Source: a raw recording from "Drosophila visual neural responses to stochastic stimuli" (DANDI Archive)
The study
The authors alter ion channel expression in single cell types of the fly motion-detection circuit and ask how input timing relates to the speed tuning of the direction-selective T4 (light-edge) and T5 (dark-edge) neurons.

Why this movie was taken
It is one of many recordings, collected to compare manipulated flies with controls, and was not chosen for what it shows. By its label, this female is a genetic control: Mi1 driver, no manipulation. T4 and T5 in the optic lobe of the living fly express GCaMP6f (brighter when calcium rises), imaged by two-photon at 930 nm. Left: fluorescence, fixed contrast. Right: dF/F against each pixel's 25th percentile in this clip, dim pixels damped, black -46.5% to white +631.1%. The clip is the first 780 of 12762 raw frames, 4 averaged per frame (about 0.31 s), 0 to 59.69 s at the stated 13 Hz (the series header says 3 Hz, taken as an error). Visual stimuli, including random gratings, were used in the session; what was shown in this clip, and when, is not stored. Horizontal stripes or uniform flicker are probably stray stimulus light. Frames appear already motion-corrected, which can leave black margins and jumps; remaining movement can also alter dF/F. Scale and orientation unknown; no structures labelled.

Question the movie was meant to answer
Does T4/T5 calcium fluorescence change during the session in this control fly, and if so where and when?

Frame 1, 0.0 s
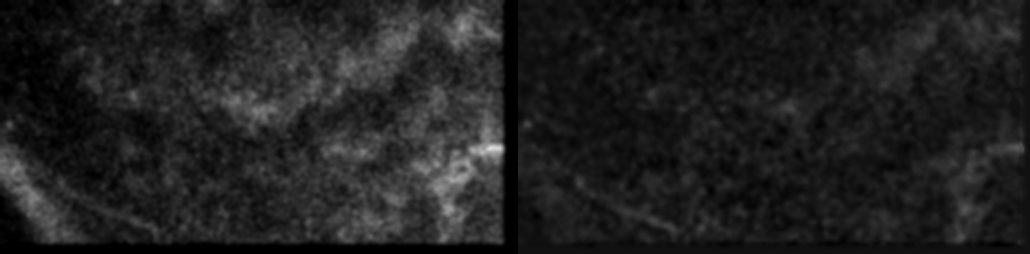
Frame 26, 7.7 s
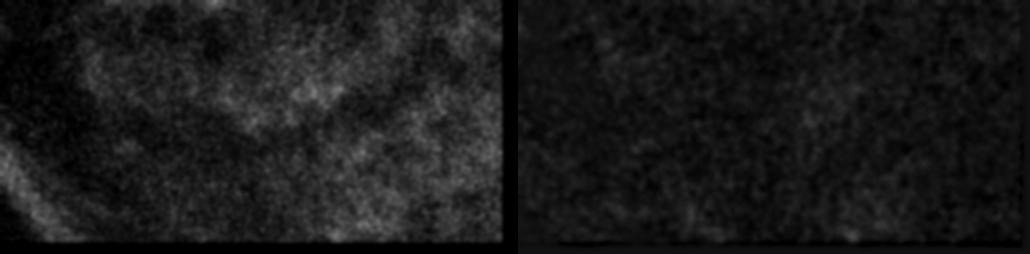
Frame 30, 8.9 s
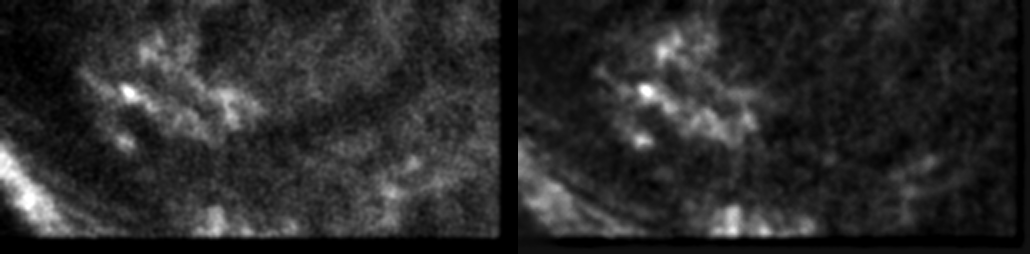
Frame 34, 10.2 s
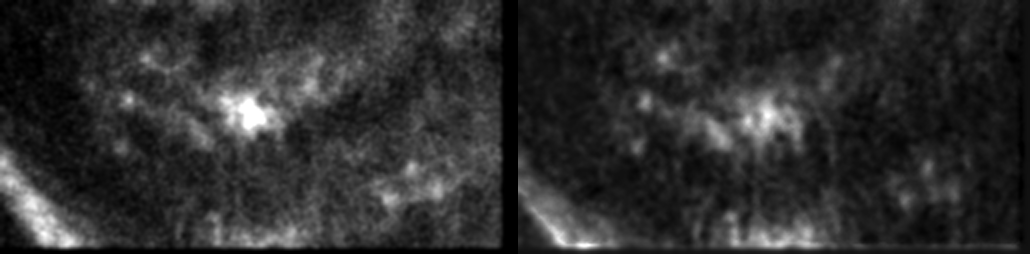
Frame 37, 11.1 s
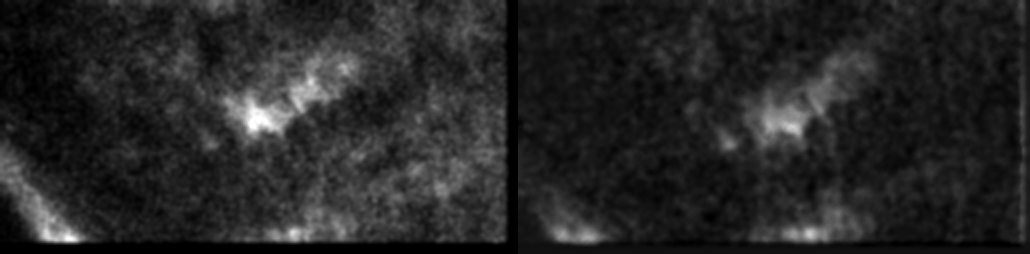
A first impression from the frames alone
The opening calcium rise may be the tail of an earlier cycle, not an onset response to scanning or stimulus light. Note 1 left the broad rise at 0.3-0.6 s as a guessed onset response. About 24.5 s later (near 25 s) the same neuropil on both sides of the gap shows its other broad joint rise. In the close-ups a pair of puncta across the gap stands out at 1.5 s. A pair at nearly the same site is very bright at 25.5 s and again at 49.2-51.1 s. The branching process at the field edge (0.0 s, weak again at 2.5-3.7 s) also has a counterpart of similar shape and place at 28.3 s, and activity near there at 51.1 s. If the stimulus cycles, as other control flies suggest, the clip opens mid-cycle and these cells were already being driven. This adds a third repeat to the cycle.

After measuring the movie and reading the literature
Opening glow recurs in place; cause stays open
In six of six fly recordings, motion-detecting neurons glow in the first second, and in this fly some of the same spots light up again 24 to 28 seconds later, but without a stimulus log we cannot tell a response to the start from the end of an earlier stimulus cycle.

What cannot be run comes first: there is no stimulus log and no frame before frame 1, so the cause of the opening glow cannot be decided here.

What is seen is sound. T4 and T5 neuropil in this control fly brightens to +45 % within 0.6 s and then fades, while tissue-free pixels stay flat. After registration, two of two puncta bright at 1.2-1.5 s lie exactly where a pair lights at 25-26.5 and 49-52 s; the edge branch returns too, but at 28 s and in the opposite order. Drift is therefore not the reason for the match. These neurons can be driven at both times; that does not show that a stimulus preceded the recording.

An opening transient appears in six of six movies, each a different fly, and activity recurs at about 24 s in all six. The cycle is equally clear without the opening, so the opening is not evidence for it. Its map resembles the light-falling phase, beyond a quiet control, in three of six movies in the first second. This suggests some OFF-responsive cells, perhaps T5; that is inference.

My first draft rejected a continuing cycle from screen light. Rerun with tissue leakage removed, the test is split. In the cleanest movie, other3, light is already low where a running cycle predicts about a fifth to a quarter of plateau. In other2 it drops abruptly after frame 1, as a screen going dark would. But in other5 it starts at about 0.4 and falls, as a running cycle predicts, and in main and other4 the answer depends on the assumed period. The rise after frame 1 is clear in three of six and excludes only a purely decaying tail. The light-falling events peak near 23-25.5 s, one cycle after the opening, which fits the finding. The order test favours no replay in main but is weak elsewhere.

I therefore prefer a start-locked response (0.5) over a cycle already running (0.2), laser onset (0.17) and photophysics or focus (0.1), and call the interpretation undecided.

Could processing have made it? Four-frame averaging hides the exact onset in the first 0.3 s; the clip is the first 780 stored frames, and whether the stored file was trimmed is unknown. dF/F uses a 25th percentile of this clip and weights edges, so I used the fluorescence panel. A single plane cannot exclude focus settling. Averaging would not make discrete puncta recur in register.

The nearest paper opened, PMC13211874, reports little T4/T5 response to flashes in controls and does not treat recording start in the passages read. The source paper could not be opened. Whichever cause holds, it is an ordinary response or start effect, so interest is low.

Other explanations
1. Clip opens in the light-falling part of a cycle already running (the finding's main idea): about 0.2, raised from my first draft. For: puncta recur 2 of 2 near 24 and 48 s; the light-falling events peak at about 23-25.5 s in 6 of 6, so one cycle earlier is about 0-1.5 s, where the opening peaks; other5's light level fits; other2 openings match best at 24.3 and 48.6 s. Rising after frame 1 excludes only a purely decaying tail, not an event in progress. Against: other3's light; branch at 28 s and reversed order; in main, forward and reversed matching are equal (0.30 each, at 6.2 s) where the control gives 0.35 v 0.26, but that control is flat in 2 of 6 movies and fails in other6. In main the light test depends on the period assumed: at 24.0 s predicted 0.25-0.61 against observed -0.23 to 0.03; at 25.2 s predicted -0.02 to 0.09, which agrees. other4 likewise: predicted 0.18-0.88 at 21.8-23.1 s, but -0.34 to 0.01 at 24.0 s, observed -0.18 to -0.11.
2. Laser or scanner onset seen by the eye: about 0.17. For: start-locked, broad. Against: site resemblance in 3 of 6. Not separable without the log.
3. Fluorophore photophysics, bleaching, focus settling or movement: about 0.1. For: main map follows brightness (r 0.83), slow decay. Against: frame 1 is not the maximum; branch and puncta change separately.

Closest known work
Nearest paper opened: PMC13211874 (passages only), GCaMP6f two-photon imaging of T4/T5 with full-field flashes and moving edges. Same: cells, indicator, screen synchronised to the microscope. Differs: the passages read do not describe the first seconds of a recording; control T4/T5 respond little to flashes, which weakens a simple flash account. Left as new: only the description of a recording-start transient in six clips, whose cause is unknown. Not opened, abstracts only: PMC5582866 and PMC6917495 (T4 ON and T5 OFF direction selectivity), PMC8371135 (inputs to T5). No paper found on a start transient in T4/T5; the search was limited.

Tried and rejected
Raw correlation of opening with later events in main (0.53, 0.47): 0.04 and 0.14 after removing mean brightness. Light-phase argument of my first draft: rerun with tissue leak removed and several periods (a check stopped with a script error after the main movie); it no longer rejects a continuing cycle except in other3, so I withdrew it as decisive. Rise after frame 1: withdrawn as proof against mid-cycle opening, clear in 3 of 6 only. Per-frame best matches: constant at 24.3 s (other2) and near 48 s (other4) rather than advancing, but the control is weak there. Whole-field lag correlation without the opening: unchanged, uninformative. other6 light trace: unusable.

